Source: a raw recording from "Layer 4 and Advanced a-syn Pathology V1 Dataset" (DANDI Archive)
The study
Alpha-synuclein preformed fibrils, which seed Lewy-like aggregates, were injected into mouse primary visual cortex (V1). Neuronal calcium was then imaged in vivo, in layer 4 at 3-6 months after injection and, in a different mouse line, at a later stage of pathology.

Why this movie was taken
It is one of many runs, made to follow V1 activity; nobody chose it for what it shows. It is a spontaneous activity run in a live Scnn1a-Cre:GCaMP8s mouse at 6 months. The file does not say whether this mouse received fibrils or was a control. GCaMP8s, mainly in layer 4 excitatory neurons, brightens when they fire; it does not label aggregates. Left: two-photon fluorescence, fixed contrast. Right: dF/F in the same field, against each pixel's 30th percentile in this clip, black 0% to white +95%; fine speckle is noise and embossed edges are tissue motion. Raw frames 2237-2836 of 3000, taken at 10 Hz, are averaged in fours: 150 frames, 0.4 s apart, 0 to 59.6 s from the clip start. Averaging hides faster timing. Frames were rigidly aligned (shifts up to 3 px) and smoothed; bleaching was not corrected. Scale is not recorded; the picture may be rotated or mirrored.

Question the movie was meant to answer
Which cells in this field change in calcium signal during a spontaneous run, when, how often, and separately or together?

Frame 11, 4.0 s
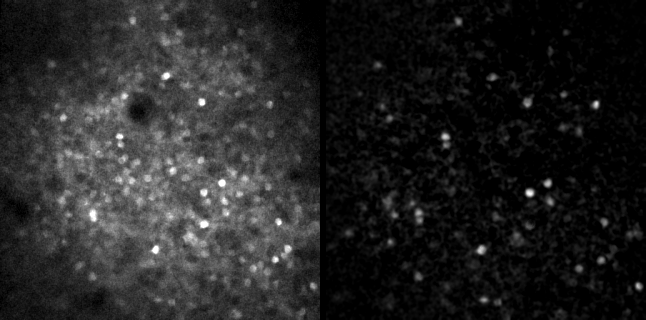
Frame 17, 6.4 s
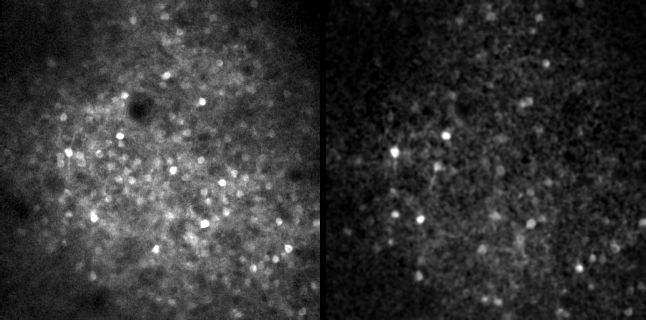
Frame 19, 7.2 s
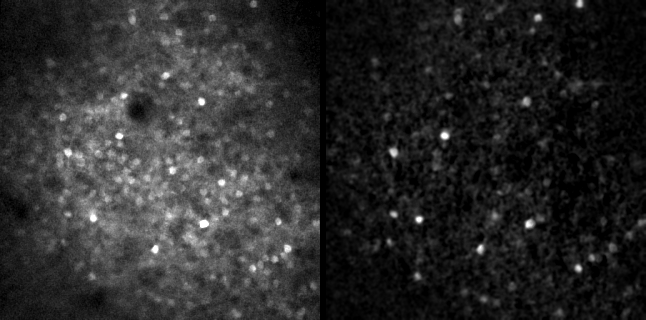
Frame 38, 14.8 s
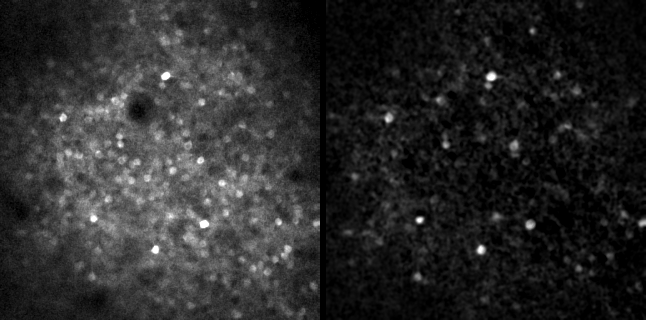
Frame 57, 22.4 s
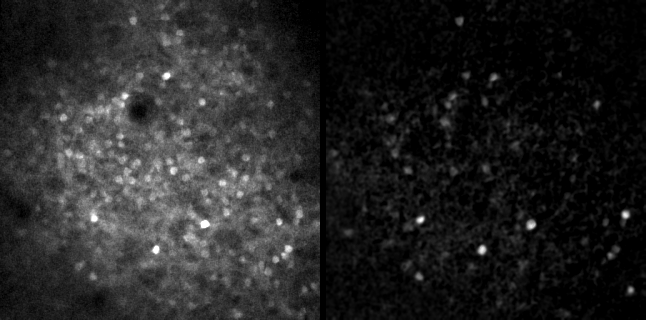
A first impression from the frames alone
One neuron may hold a single active state for about 40 s, through the first deep lull. The notes describe this site as separate episodes: dF/F from below zero to baseline at 2.8 s, one of three long-active cells to about 30 s, and a soma active at 37.6 to 44 s. The close-ups place all of these at the same position. That site is a dark hole in dF/F at 0.8 s, a filled bright disc from 4.8 s, still bright in raw fluorescence at 28.8 to 32.0 s when almost no other cell stands out in dF/F, and a dark hole again at 46.8 to 56.0 s. Its reference is taken mostly from its active state, so dF/F hides much of the elevation. GCaMP8s usually dims within about a second of isolated spikes, so sustained spiking, a depolarized plateau, or impaired calcium clearance are candidates. Impaired clearance would matter in an alpha-synuclein study, but treatment is unknown. The onset precedes the 42 s movement; the offset overlaps a probable depth change and is less certain.

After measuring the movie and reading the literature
One long-active neuron dims, then switches back on
One neuron in a mouse's visual cortex stayed above its resting brightness for about 43 seconds, but its apparently steady glow was partly the picture hitting its brightness limit: the cell lost about two thirds of its extra signal around 32 seconds, then brightened again abruptly.

What cannot be tested comes first. No spikes were recorded, the full 10 Hz run was not available, the cell could not be found in other movies, and treatment is unknown. The cause is therefore inferred, and the result concerns one cell.

What is seen is a neuron that brightens at about 2.4-5 s, stays high until about 27 s, dims strongly by 31.6 s, brightens abruptly at 35.6 s and fades from 42 to 48 s. It looked like one steady state because most of its pixels sit at the display ceiling. The dF/F panel is not clipped there and shows the trough, which lies at about 0.35 of the plateau rise; the range is 0.26-0.40 across calibration choices, and apertures and shift correction give 0.32-0.35. The first reader keeps two points: the cell never returned to its 0.8 s level, and above a 30% threshold it makes a single 43.2 s run. Above half range the longest run is 26.4 s.

Movement does not explain it. Fifty-three low-amplitude control somata changed by no more than 0.13 of baseline in every window, while the target changed by +0.99 at onset, -0.81 into the trough, +0.62 at 35.6 s and -1.31 at offset. The template does dip at 42-43 and 46.8 s, so the shape of the offset is less certain.

The likeliest explanation is ordinary sustained or renewed firing. The rises at 35.6 and 38.4 s survive shift correction and need fresh calcium entry. The final fall took 4.4 s; 16 of 52 falls in the field were slower. Impaired clearance is not needed, although the first decline, tau 4.3 s, is on the slow side. Evidence for a shared event at 35.6 s is modest: 7 of 44 active cells rise, but 7 of 149 frame steps have that many.

The cell did fade later than most in the lull: 0.53 against a median of 0.14, with three of 44 higher. Runs of 20 s above half range occurred in 3 of 44 cells here and 3 of 47 and 2 of 17 in two other movies of this mouse, and in none of 84 qualifying cells in three movies of other mice. At a 40% threshold 4 of 62 cells in another mouse qualify, so I claim no mouse or disease effect.

Averaging four frames could merge bursts into a plateau, and the excerpt's percentile reference hides part of the elevation, but neither creates the brightening or trough. Slow single-neuron firing changes are known in slices (PMC5766587), and fibril-seeded S1 had unchanged transient decay (PMC8643497). Only this in vivo example is new. The record does not report it, and no source paper was found.

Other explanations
1. Display saturation makes the flat, filled, single state. Shown for the flatness; it does not make the brightening.
2. One continuous state with a partial dip, as first read. Not excluded as wording: the run is 43.2 s at a 30% threshold. Excluded as a constant level.
3. Impaired calcium clearance as main cause. About 8%. For: tau 3.4-4.3 s in this cell. Against: ordinary falls for this field, median 2.4-4.6 s in four other movies, a neighbour at (225,201) with tau 2.9 s, and the renewed rises. It could still lengthen the tails; firing may not stop abruptly, so tau only limits clearance from above.
4. Depolarized plateau without spikes. About 10%; untestable here.
5. Depth change or movement for the whole event. About 2%. Against: 53 control somata stable in all windows, block correlation 0.96-0.98. For a contribution at offset: local template correlation dips at about 42-43 and 46.8-47.2 s, and a second spot appears at (214,225) at 42.0 s.
6. Neuropil or population drive. The target follows the full-frame mean weakly within 4.8-41.6 s (r=0.32), but not the mean of the other active cells over the clip (r=0.03). Ring changes are far smaller than the soma's. Neighbours are not all silent: of 20 within 45 px, 2 rose at onset, 3 at 35.6 s and 4 over the offset window, so local co-activation is possible.

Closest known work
Nearest opened on slow firing: PMC5766587 (passages): mouse somatosensory cortex slices; firing of single neurons fluctuates over milliseconds to tens of seconds. Same: slow single-neuron changes in spontaneous activity. Differs: in vitro, spikes, other area.
Nearest opened on pathology: PMC8643497 (passages): mouse S1 after striatal fibrils; more frequent and larger transients, unchanged decay kinetics in isolated transients; cites slower decay in a transgenic line. Differs: other area, isolated transients, known controls.
PMC10060165 (passages): jGCaMP8s is the sensitive, slow-decay variant and saturates at fewer spikes than jGCaMP7. Indicator background only.
Left as new: only this in vivo layer 4 example. Other papers were seen as search results only.

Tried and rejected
Left-panel trace alone: clipped and falsely flat. Unsaturated rim pixels: noisy, but show the same trough. Matching fields within the mouse: cross-correlation peaks 0.12-0.13, the same as for other mice. My earlier statement that neighbours do not rise at onset was too strong: 2 of 20 do, so low-amplitude control somata were tested instead. The 27.2 s rise as evidence of renewed firing: dropped. A mouse-specific excess of long runs: threshold-dependent. Not runnable: 10 Hz trace over all 3000 frames, recurrence outside the clip, injection status, electrical recording.
Excerpting and processing: the 60 s excerpt truncates runs already under way at 0 s and sets the 30th-percentile reference high for long-active cells, which hides the elevation in dF/F; four-frame averaging can merge separate bursts into a smooth plateau; fixed contrast clips the top. None of these creates the brightening or the trough.

